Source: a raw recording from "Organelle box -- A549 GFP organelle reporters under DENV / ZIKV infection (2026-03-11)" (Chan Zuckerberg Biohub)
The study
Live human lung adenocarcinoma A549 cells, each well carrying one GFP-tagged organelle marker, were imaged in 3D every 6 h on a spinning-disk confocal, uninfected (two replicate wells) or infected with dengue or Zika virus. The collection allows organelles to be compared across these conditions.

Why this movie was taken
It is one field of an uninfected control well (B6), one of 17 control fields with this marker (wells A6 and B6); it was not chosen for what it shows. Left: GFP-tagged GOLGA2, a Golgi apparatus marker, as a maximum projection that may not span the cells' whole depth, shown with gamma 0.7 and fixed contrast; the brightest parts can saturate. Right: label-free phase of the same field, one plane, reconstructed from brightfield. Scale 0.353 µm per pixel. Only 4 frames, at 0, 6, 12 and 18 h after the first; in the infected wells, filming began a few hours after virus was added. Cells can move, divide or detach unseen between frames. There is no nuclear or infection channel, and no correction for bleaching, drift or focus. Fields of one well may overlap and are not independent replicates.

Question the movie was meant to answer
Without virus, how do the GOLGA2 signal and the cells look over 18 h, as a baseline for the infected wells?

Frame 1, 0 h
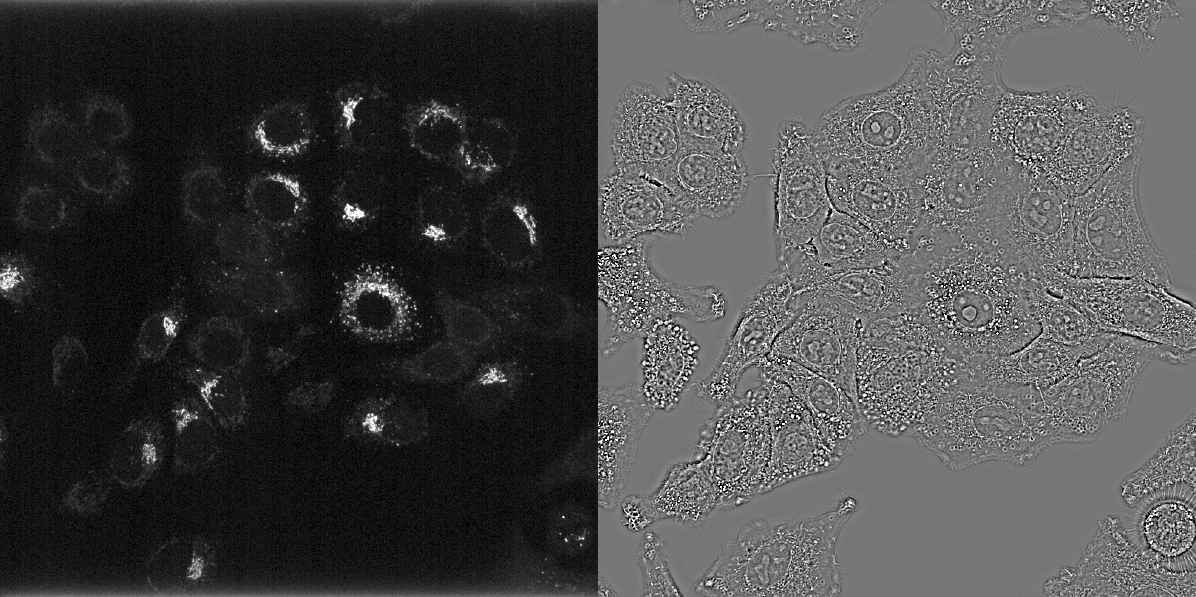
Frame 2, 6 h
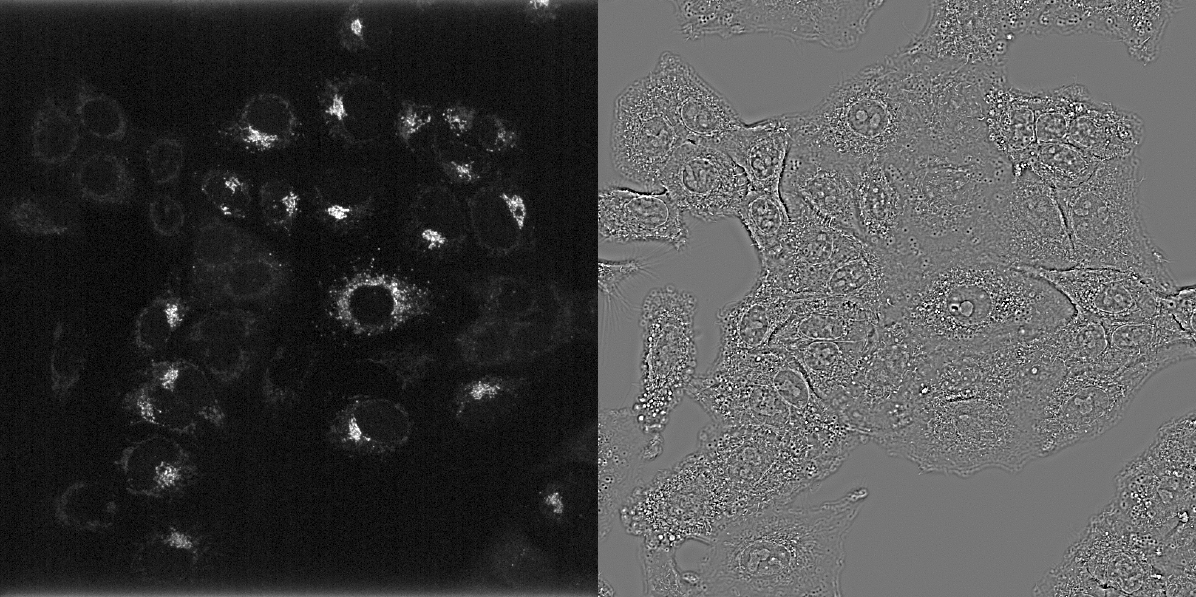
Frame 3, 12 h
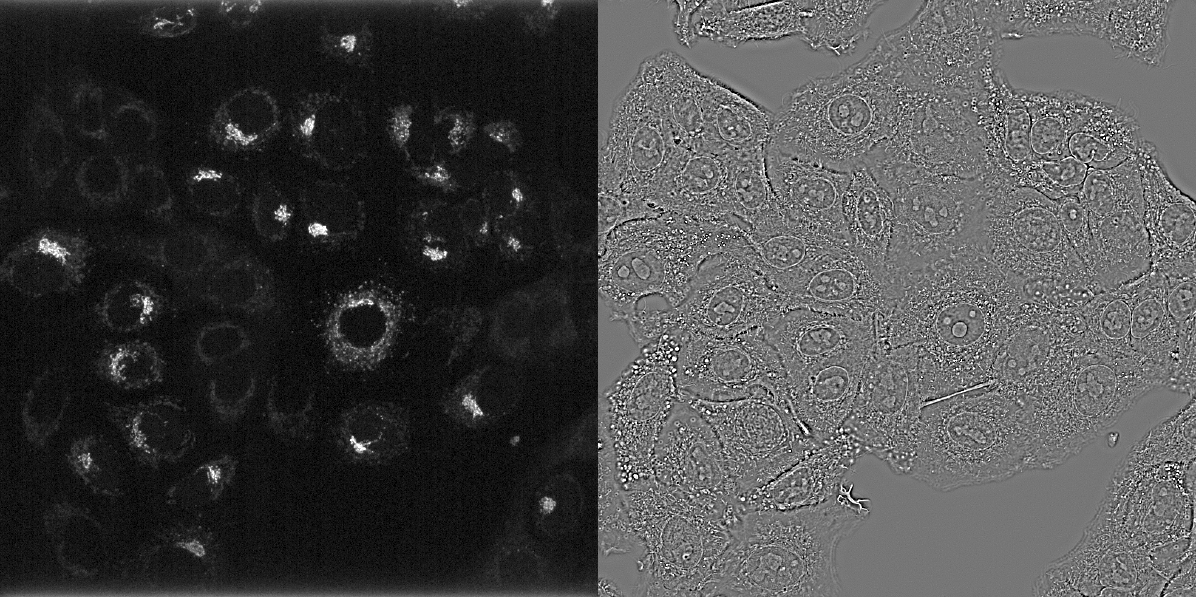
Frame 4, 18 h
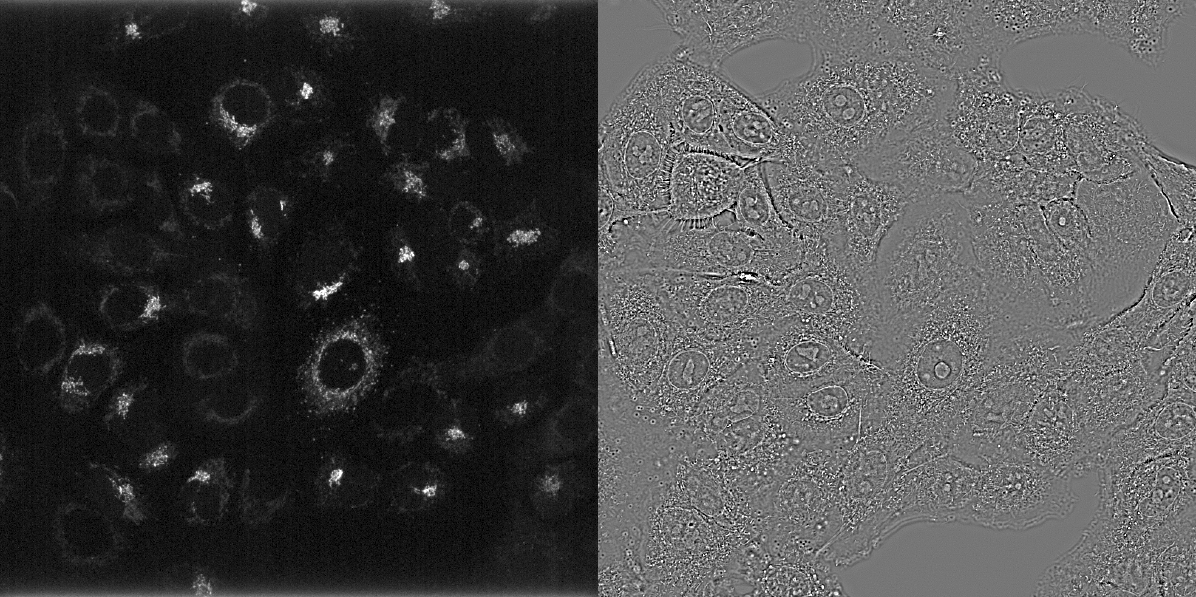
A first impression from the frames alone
A dispersed Golgi persists 18 h while its puncta become finer and the GOLGA2-free nuclear area widens. The notes record that this cell's puncta persist and become more even. They do not describe two other trends. At 0 h the puncta are coarse, discrete and scattered outward, but by 12-18 h they form a finer, more continuous ring. The dark central disc also looks wider in each close-up, by roughly a quarter in diameter from first to last, judged by eye. The nucleus may be growing or flattening, or Golgi elements lying over it may have cleared to the side. Growth without division would fit a cell that is arrested or moving towards polyploidy. Separate elements that become finer would suggest slow reorganisation into mini-stacks rather than a static defect. Both readings are inference, and a focus change could mimic either one.

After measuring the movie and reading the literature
Scattered-Golgi cell: nucleus widens, dots dim
In one uninfected lung-cancer cell whose Golgi is scattered around the nucleus, the nucleus widened by about 40% in area over 18 hours while the Golgi dots became dimmer and more evenly spread without clear sign of splitting into finer ones, which most simply reflects ordinary nuclear growth or flattening.

What cannot be tested comes first: growth versus flattening needs the z-stack, and arrest or polyploidy needs DNA content and lineage. The result is one cell.

One large, granule-rich cell in an uninfected field keeps its Golgi marker scattered round the nucleus at 0, 6, 12 and 18 h. The first reader saw a widening dark centre and finer puncta. They come apart when measured.

The widening is real and mostly nuclear. The phase rim encloses 172, 194, 208, 240 µm², agreeing with an ellipse fit and jittered starts: +40% in area, +18% in diameter. The GFP-free hole widens by 27% in diameter, because Golgi overlapping the upper nuclear edge at 0 h later does not. The reader's own refutation, a constant phase outline, fails.

Fining is not supported. Spot width, spacing and number stay level, as does texture normalised to the ring's own brightness. Splitting the puncta of frame 1 in software lowers that texture measure by a third to a half, so it detects splitting, and frame 4 shows none. It did not clearly detect uniform shrinkage of the pattern, and autocorrelation width did fall, so fining is unproven rather than excluded. What changed is brightness, nearly halved, and evenness. Scaling frame 1 by 0.56 reproduces the later punctum amplitudes, but not the loss of a 3:1 upper/lower imbalance. Median puncta brightness fell in 6 of 7 measured cells, so dimming is not special to this one; bleaching, expression and focus are not separated.

Widening is not general. Of 7 large or scattered-Golgi cells in four control fields, 3 widened, 3 narrowed and 1 was unresolved. A global focus change would not give both signs, but only one comparison cell shares the target's field. The GFP is a maximum projection and phase is one plane, so a different slice through a domed nucleus could have contributed to the outline, and the projection could hide or reveal Golgi over the nucleus. Gamma and saturation affect how coarse the bright early puncta look; measurements were made after undoing gamma, and 42 pixels were saturated at 0 h.

The simplest reading is ordinary interphase growth, flattening or both. In cycling MDA cells nuclear area roughly doubles per cycle and is impaired in arrested cells (PMC8242012); nuclei flatten in G1 (PMC6726894). Growth alone gives no support to arrest. Scattered GM130 is already described in senescent fibroblasts (PMC4661525). Large cells with scattered or part-scattered Golgi occur in all 3 other control fields opened, a useful caution: in this dataset such a Golgi is not by itself a sign of infection.

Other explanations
1) Arrest or movement to polyploidy (reader's): about 12%. For: large cell, 240 µm² nucleus, no division in 18 h. Against: arrested cells in PMC8242012 had impaired nuclear growth; growth does not discriminate. Needs DNA content and lineage; not runnable.
2) Reorganisation into finer mini-stacks: about 8%. For: autocorrelation width fell. Against: width, spacing, count, normalised texture level; splitting control detected, data show none. Uniform shrinkage or sub-pixel change not excluded.
3) Focus or projection depth mimicking the widening: about 8%. Against: sharp phase rim in all 4 frames; opposite signs in other cells; though only A shares the target's field, and phase is one plane, so a change of slice through a domed nucleus could contribute to the outline. Nucleolus estimate rose only 22 to 28 µm².
4) Dimming, saturation and gamma mimicking 'fining': about 70% for that part. Median amplitude fell in 6 of 7 cells (Q 0.234 to 0.095, P 0.173 to 0.068, R 0.094 to 0.056, S 0.071 to 0.046, A 0.089 to 0.049, target; T 0.046 to 0.048). Bleaching, expression and focus are not separated: total GFP fell in 4 of 7 (target, Q, P, R), not clearly in A, S, T. Normalised granularity fell in A (0.78 to 0.63), Q (0.60 to 0.51), R (0.59 to 0.34) and S (0.50 to 0.41), rose slightly in P and T, and field-wide main 0.308 to 0.266: some blur or real smoothing elsewhere is possible.
5) Golgi clearing off the nuclear edge: real, secondary (ratio 0.82 to 0.94).

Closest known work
Nearest: PMC8242012 (opened, passages): single-cell time-lapse, nuclear area up roughly two-fold over a complete cycle, impaired in arrested cells; same: live nuclear area; differs: FUCCI MDA cells, osmotic stress, no Golgi. What is left as new: only the pairing of such widening with a persistently scattered Golgi, in 1 cell.
PMC6726894 (opened, passages): nuclei flatten in G1 in HeLa, MEF, MRC5; differs: height, no Golgi.
PMC10850064 (opened, passages): nuclear volume over the cycle, rising on spreading; differs: volumes, other lines.
PMC4661525 (opened, passages): GM130 compact in young, dispersed in senescent fibroblasts; differs: fixed, replicative senescence.
PMC6199859 (opened, passages): staurosporine makes flat polyploid giant A549 cells; retrieved passages held nothing on Golgi.
PMC3599314, PMC10380821 (search abstracts only, not opened): endoreplication in etoposide-treated A549; giant-cell subpopulations in tumour lines.

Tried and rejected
First boundary tracer collapsed to circles. Ellipse fit failed on several low-contrast or cropped nuclei (E2, P1, P4, Q2, R1, R2, S3, T2, V1, Y3), not used. Free phase outline failed for R2 and S1. Scripts crashed in checks (the latter after useful lines; its unfinished dimmed-plus-noise control was run in a check and left texture unchanged). Neighbours E, Y, V not reliably measurable. ZIKV_8 outlines plainly missed the nuclei in phase and were not used.

